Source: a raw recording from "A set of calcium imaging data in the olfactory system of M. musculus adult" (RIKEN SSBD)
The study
In vivo two-photon GCaMP imaging of sensory neuron cell bodies, their axon terminals in glomeruli, and mitral/tufted cells, comparing activity during different nasal airflows and odor dilutions.

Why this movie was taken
It is one recording of many, from a series comparing periodic and continuous airflow with odor. Two periodic-airflow movies share this caption. It films the olfactory bulb of a living mouse, inferred to show mitral/tufted dendrites in glomeruli. GCaMP (variant and mouse line not recorded) brightens when calcium rises. Odor: 'Hex' (hexanoic acid or hexanal) 1:100; one artificial sniff per 0.6 s; all inferred from labels and signals. Stimulus times are not recorded; onset near 54 s is inferred from other sampled trials. Both panels show the same 509 x 24 µm strip, 0.66 µm per displayed pixel. Top: fluorescence, lightly smoothed. Bottom: dF/F against the 47-52 s mean, 4 µm blur: black no change, red +30%, yellow +80%, white +150% or more, blue -25%, cyan -50%. Frames average 3 scans, 0.106 s apart, 47.0-68.8 s of a 76 s recording. Without motion or bleaching correction, movement or focus shifts can mimic signal; detector offset is not subtracted.

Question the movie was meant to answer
Does fluorescence along the strip change with the sniff cycle or around the inferred odor time, and if so where, when and in which direction?

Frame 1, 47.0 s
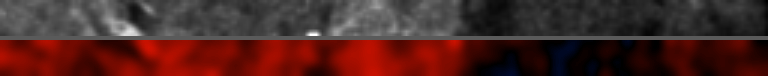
Mitral and tufted cells, the bulb's output neurons, are probably being filmed where their apical dendrites branch into tufts inside glomeruli. Each glomerulus gathers the axons of sensory neurons that express the same odorant receptor. Those axons release glutamate onto the tufts, while periglomerular and other local interneurons shape the response. Calcium entering through glutamate receptors and voltage-gated channels brightens GCaMP, whose slow decay smooths over the spikes. Airflow alone can drive this circuit, because many sensory neurons also respond to mechanical pressure, so each artificial sniff may bring a calcium pulse even before odor. The experiment asks how hexanoic acid or hexanal changes that rhythm.

Now, about 7 s before the inferred odor onset, the circuit is not silent. Calcium appears raised by roughly 15-25% over most of the first three-fifths of the strip, while the dimmer neuropil beyond stays near its average, with only a weak rise toward the far end. The sharp edge of the raised zone coincides with a drop in resting fluorescence, which suggests a boundary between glomeruli with different input or GCaMP content. The reference includes this moment, so the rise may be one sniff-driven peak or a slower fluctuation. A focus shift could also mimic it; one frame cannot decide.

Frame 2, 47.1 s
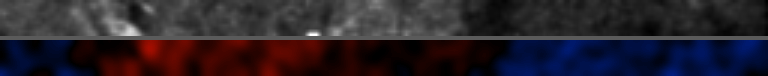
Fluorescence falls across nearly the whole strip within about 0.1 s, probably because calcium is leaving the mitral and tufted tufts after a pulse, although so fast and wide a change needs testing against movement. The bright patch in the middle of the formerly raised zone returns close to baseline and the near end dips slightly below it. The dimmer neuropil, which was already near its average, drops to roughly 5-10% below, while the stretch between the near end and the patch stays modestly raised.

Calcium pumps and buffers end each pulse. The faster GCaMPs can lose an appreciable part of their signal in 0.1 s, and a region at its average can still fall because that average includes earlier active moments. Neither the speed of the drop nor its reach into the dim side therefore rules calcium out. A small shift of the brain with breathing or heartbeat, moving tissue through the focal plane, could look the same.

Because the fall crosses the resting-brightness boundary, it weakens my earlier suggestion that this edge separates differently driven glomeruli. A sniff-linked calcium component needs repetition every 0.6 s.

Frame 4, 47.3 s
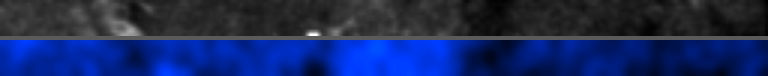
Tufts in the bright neuropil keep losing signal while the dim neuropil beyond the resting-brightness boundary starts to recover, so the two regions no longer move together. First the whole strip drops below its average. Then the brightest patch, just before the boundary, deepens from roughly 15-20% to slightly more than 25% below, and the dim side eases back toward about 10% below.

That patch is about 85 µm wide, a plausible size for one mouse glomerulus. Its separate course partly restores the boundary reading I had weakened: mitral and tufted tufts there may be clearing calcium as sensory input pauses between sniffs, perhaps helped by periglomerular inhibition. The fall from peak to this low has taken about 0.3 s, half a sniff cycle, and a fast GCaMP could contribute to it. Landmarks barely shift sideways, but axial movement could still dim regions unequally. A rebound over the next 0.3 s would fit a sniff rhythm, though cyclic motion could produce one too.

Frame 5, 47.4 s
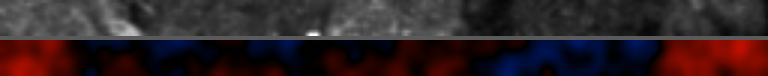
Most of the strip rebounds within about 0.1 s, so mitral and tufted tufts may be receiving a new burst of sensory glutamate, which GCaMP can report faster than it reports calcium clearance. The bright patch before the boundary climbs from about 25% below its average to near it. Both ends overshoot to roughly 15% above, while the dim neuropil between the boundary and the far end stays near or slightly below average.

The far end's rise stops sharply where resting fluorescence changes, so it probably belongs to a separate glomerulus. Such patchiness would suit glomeruli differing in airflow sensitivity, latency or inhibition, but unequal axial motion at tissue borders could also produce it.

The pattern differs from that at 47.0 s, when the first three-fifths of the strip was raised. If the ends run ahead of the patch, this may simply be an earlier moment of the next sniff, so the mismatch does not count against a rhythm. Less than one full cycle has been seen, and tissue motion remains an alternative.

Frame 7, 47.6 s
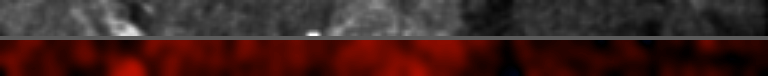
Mitral and tufted tufts in the bright patch probably reach the peak of a sniff-driven calcium pulse now, about 0.2 s after their low. Their signal climbs from near average to roughly 20% above at 47.5 s, then eases to about 15%. The two ends had already risen at 47.4 s, so they lead the patch by up to about 0.1 s. Glomeruli can differ in response latency, which would give such a lag, but tissue moving through focus could also produce it.

By 47.6 s the first three-fifths of the strip is raised again and the dim neuropil is only weakly above average, much as at 47.0 s. That 0.6 s return matches the artificial sniff, with the 47.4 s pattern as an earlier phase of the same cycle.

One repeat is thin evidence. The far end loses most of its rise within 0.1 s, which a fast GCaMP reporting a brief pulse could do, so the speed alone does not point to motion. Movement paced by airflow is still not excluded.

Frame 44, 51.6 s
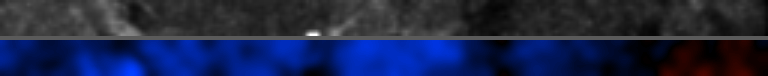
The mitral and tufted tufts are still in their pre-odor rhythm, now probably the circuit's response to pulsed airflow. The bright patch, about 25% below average at 50.9 s, climbs to roughly 25% above by 51.1 s, then declines more slowly to about 20% below at 51.4-51.6 s. Fast glutamate-driven calcium entry followed by slower clearance would give this shape.

The far end again leads, reaching its high about 0.1 s before the patch, and it is already rising at 51.6 s. Both regions peak about 3.6 s after the corresponding highs near 47.4-47.5 s, as expected for six 0.6 s sniffs. The dim neuropil swings only weakly, so glomeruli probably differ in airflow drive and latency.

The far end takes about 0.4 s to fall from high to low, a course that suits calcium clearance. Fine processes stay recognisable, and in place, at highs and lows, further favouring calcium, although cyclic axial movement remains possible.

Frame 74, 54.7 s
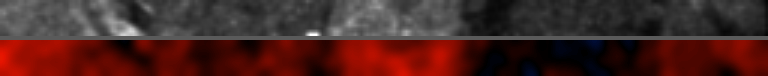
The mitral and tufted tufts are still following the airflow rhythm, with no clear odor response although the inferred onset at 54 s has passed. In the bright patch, calcium signal is about 20% above average at 54.1 s, falls over 0.4 s to roughly a quarter below, then regains about 20% above within 0.2 s. That range, fast rise and slower decay match the pre-odor cycle, and the highs still fit 0.6 s spacing from 51.1 s.

Both ends reach their low about 0.1 s before the patch and recover first, while the dim neuropil swings less and less regularly. The persistent order suggests stable differences in glomerular latency and drive. Glutamate imaging on mitral and tufted dendrites shows comparable, repeatable latency differences between glomeruli during odor (PMC8059884). Axial motion paced by airflow could also repeat this way.

Odor may not yet have reached the receptors, or these glomeruli may respond weakly to it. A receptor-driven response would more likely appear as a changed amplitude, phase or mean over the next sniffs.

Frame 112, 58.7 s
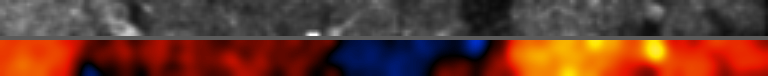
The odor has probably reached the receptors: mitral and tufted tufts in the formerly dim neuropil, which airflow barely drove, now respond most strongly. At about 55.2 s their calcium signal leaves baseline and within 0.2-0.3 s stands about 140% above it, rising past 150% over half the zone. By 58.7 s it cycles from about 30-40% above the pre-odor average at the low to roughly 120% at the high, so calcium no longer clears between sniffs. The raised zone, about 100 µm wide with sharp edges, suggests one glomerulus whose receptor binds the odorant. A round, cell-sized body about 12 µm wide at its margin brightens too, its peaks growing over the first sniffs, perhaps a juxtaglomerular neuron recruited by the same input.

The near end, far end and bright patch also peak higher, near 65-80%, 50% and 45-60%, but fall to about baseline or below, so odor mainly enlarges their sniff pulses. The patch still peaks on the 0.6 s beat. The region before it peaks about 0.1 s later and builds from sniff to sniff, its lows climbing from baseline to about 15-25% above, which suggests slower drive that summates.

Landmarks hold position, so motion alone is unlikely, and my suggestion that these glomeruli might all respond weakly now fails.

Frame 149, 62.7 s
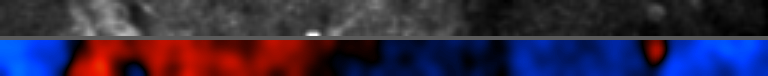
The odor-driven excitation has given way to suppression in the glomeruli that had been most strongly recruited. Their regular large pulses continue until about 60.8 s, ten in all, then stop: no eleventh follows, and the formerly dim neuropil drops below its pre-odor average by about 61.4 s. It now stays about 10-15% below. Both ends stay roughly 15-35% below, with only shallow sniff cycles.

Airflow probably continues, because the bright patch still falls to about 30% below and regains about 10% above within one beat. The region before it, whose pulses had grown throughout the odor to about 60%, decays slowly and still stays at or above average, peaking about 0.1 s after the patch. The thick near-end branches also remain raised, by roughly 15-30%. This patchwork, with landmarks in place, argues against uniform bleaching or simple movement.

The odor has probably ended, since receptor adaptation would be expected to shrink the pulses gradually. A drop below baseline suggests lost airflow drive. In other mouse work, suppressed calcium in mitral and tufted cells nearly always came with reduced glutamate input (PMC8059884), which favours less sensory release, perhaps curbed by GABA and dopamine from juxtaglomerular interneurons, over direct inhibition. The marginal cell body remains about 20% raised, so its calcium may clear slowly, or it may still be active.

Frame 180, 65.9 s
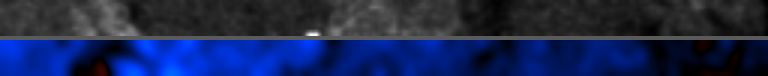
The circuit is partly returning to its airflow rhythm, as expected if the odor has ended, but suppression now occupies different glomeruli. Mitral and tufted tufts at the far end, held 15-35% below average at 62.7 s, again swing from about 25% below to 5-10% above. They peak about 0.1 s before the bright patch, as before odor. The patch keeps its beat, from about 30% below to 10-15% above, arguing against uniform bleaching.

The region before the patch has changed the other way: once at or above average, it now stays roughly 5-25% below even at its weak peak. Its excitation outlasted that of its neighbours, then probably gave way to inhibition or reduced sensory release. The near end peaks higher than at 62.7 s but remains below average. The odor-recruited neuropil is still mildly low, with shallow cycles.

The marginal cell body now returns to baseline or just below between peaks of roughly 10-15%, so it has cleared its lasting rise while still following the sniff cycle, though surrounding neuropil may contribute. The thick near-end branches have likewise sunk from their lasting rise to cycles around their average.

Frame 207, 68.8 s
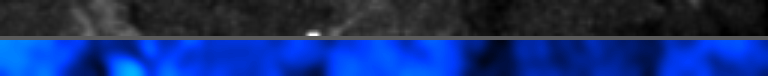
Most glomeruli again follow the airflow rhythm, so the widespread low now is the trough of a sniff, not renewed suppression, although several still cycle around a lowered mean. Mitral and tufted tufts in the bright patch rise from about 30% below average at 68.3 s to 10-15% above at 68.5 s, then fall over 0.3 s. That peak comes 29 sniffs of 0.6 s after the one at 51.1 s, so the odor did not lastingly shift its timing. The far end still leads.

The odor-recruited neuropil again swings weakly, from about 10-15% below to slightly above average, so its suppression has largely lifted. The near end peaks close to average but still sinks to about 30% below, with little more than half its pre-odor swing.

The near end and the region before the patch are therefore the slowest to recover, the latter staying about 10% below even at its peak, perhaps through lingering inhibition or reduced sensory release. Beside the near-end branches, a spot stays about 20-45% below through the cycle while the adjoining branch brightens. It dims and brightens with the sniff and had risen during the odor, so it may be a process sharing the prolonged suppression of the region before the patch; a local focus change is also possible.

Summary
Mitral and tufted tufts probably receive sensory glutamate inside glomeruli, and local interneurons shape their response. The recording shows that circuit, or less likely the sensory axons themselves, passing through three states.

From 47.0 to about 55.1 s, signal pulsed at the 0.6 s airflow rhythm. The bright patch swung about 25% to either side of its average, the far end led it by about 0.07 s, and the dim neuropil barely responded.

Between 55.1 and 55.2 s the dim neuropil left baseline, and within 0.3 s it stood about 140% above average. Ten strong pulses followed, one per sniff. Their highs eased from about 140% to 110% and their lows from about 55% to 30%, a modest decline. The cell at the zone's margin and the region before the patch instead grew from sniff to sniff, the latter to peaks near 60%.

The last large pulse came at 60.8 s, and the dim neuropil was below baseline by 61.4 s. At 62.7 s several regions lay below baseline while others stayed raised. By 68.8 s most again followed the airflow rhythm, though the near end and the region before the patch still lay about 15% below their pre-odor mean. The abrupt end after ten pulses that had weakened only a little fits odor removal better than receptor adaptation alone.

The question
Yes to both parts, although stimulus times are inferred. Sniff-linked rises and falls repeat at 0.60 s throughout the pre-odor period, strongest in the bright patch and both ends. Signal then rises from about 55.2 to 61 s, most in the dim neuropil, still pulsing every 0.6 s. At 62.7 s both ends lie 15-35% below average while the region before the patch is raised; that region falls below average by 65.9 s.

The second periodic-airflow trial of this strip repeats the baseline rhythm, the strong zone and the later suppression. In two continuous-airflow trials the 0.6 s rhythm is absent before odor and appears only with the odor response, so the baseline pulses are paced by airflow, and the odor itself is probably delivered in pulses. Heartbeat or breathing cannot explain them.

Steady landmarks, region-specific signs and falls no faster, relative to their swing, than those of the large odor pulses favor calcium over motion or bleaching. Airflow-paced axial motion may still contribute to the small baseline pulses. One odor cannot establish odor specificity.

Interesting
1. One glomerulus-sized zone barely follows airflow yet responds most to odor, in both periodic trials. Its sensory neurons may be weakly mechanosensitive but carry a well-matched receptor. Confidence is moderate. Compare clean-air pressures and odor dilutions in the same glomeruli, imaging sensory terminals too.

2. The cell at the zone's margin stays raised until about 64 s, while adjoining tissue falls below baseline from about 61.4 s. The thick near-end branches also stay raised after the odor. The cell could be an external tufted or other juxtaglomerular cell with persistent firing, or simply have slow calcium clearance. In other work, odor-responsive juxtaglomerular cells cluster within about 20 µm of the glomerulus that shares their tuning (PMC3578271). I am confident of the difference, which recurs in the second periodic trial, not its cause. Targeted electrical recording during imaging would separate these.

3. Suppression after the strong response reaches neighboring regions at different times: the ends are low at 62.7 s, the region before the patch by 65.9 s. The second periodic trial repeats this order. Reduced sensory release is favored by work in which suppressed mitral and tufted calcium nearly always accompanied reduced glutamate (PMC8059884); staggered inhibition is the alternative. Confidence is moderate, since focus changes and bleaching are uncorrected. Repeat trials with an inert reference fluorophore, then block GABA-B or D2 receptors while imaging sensory terminals.

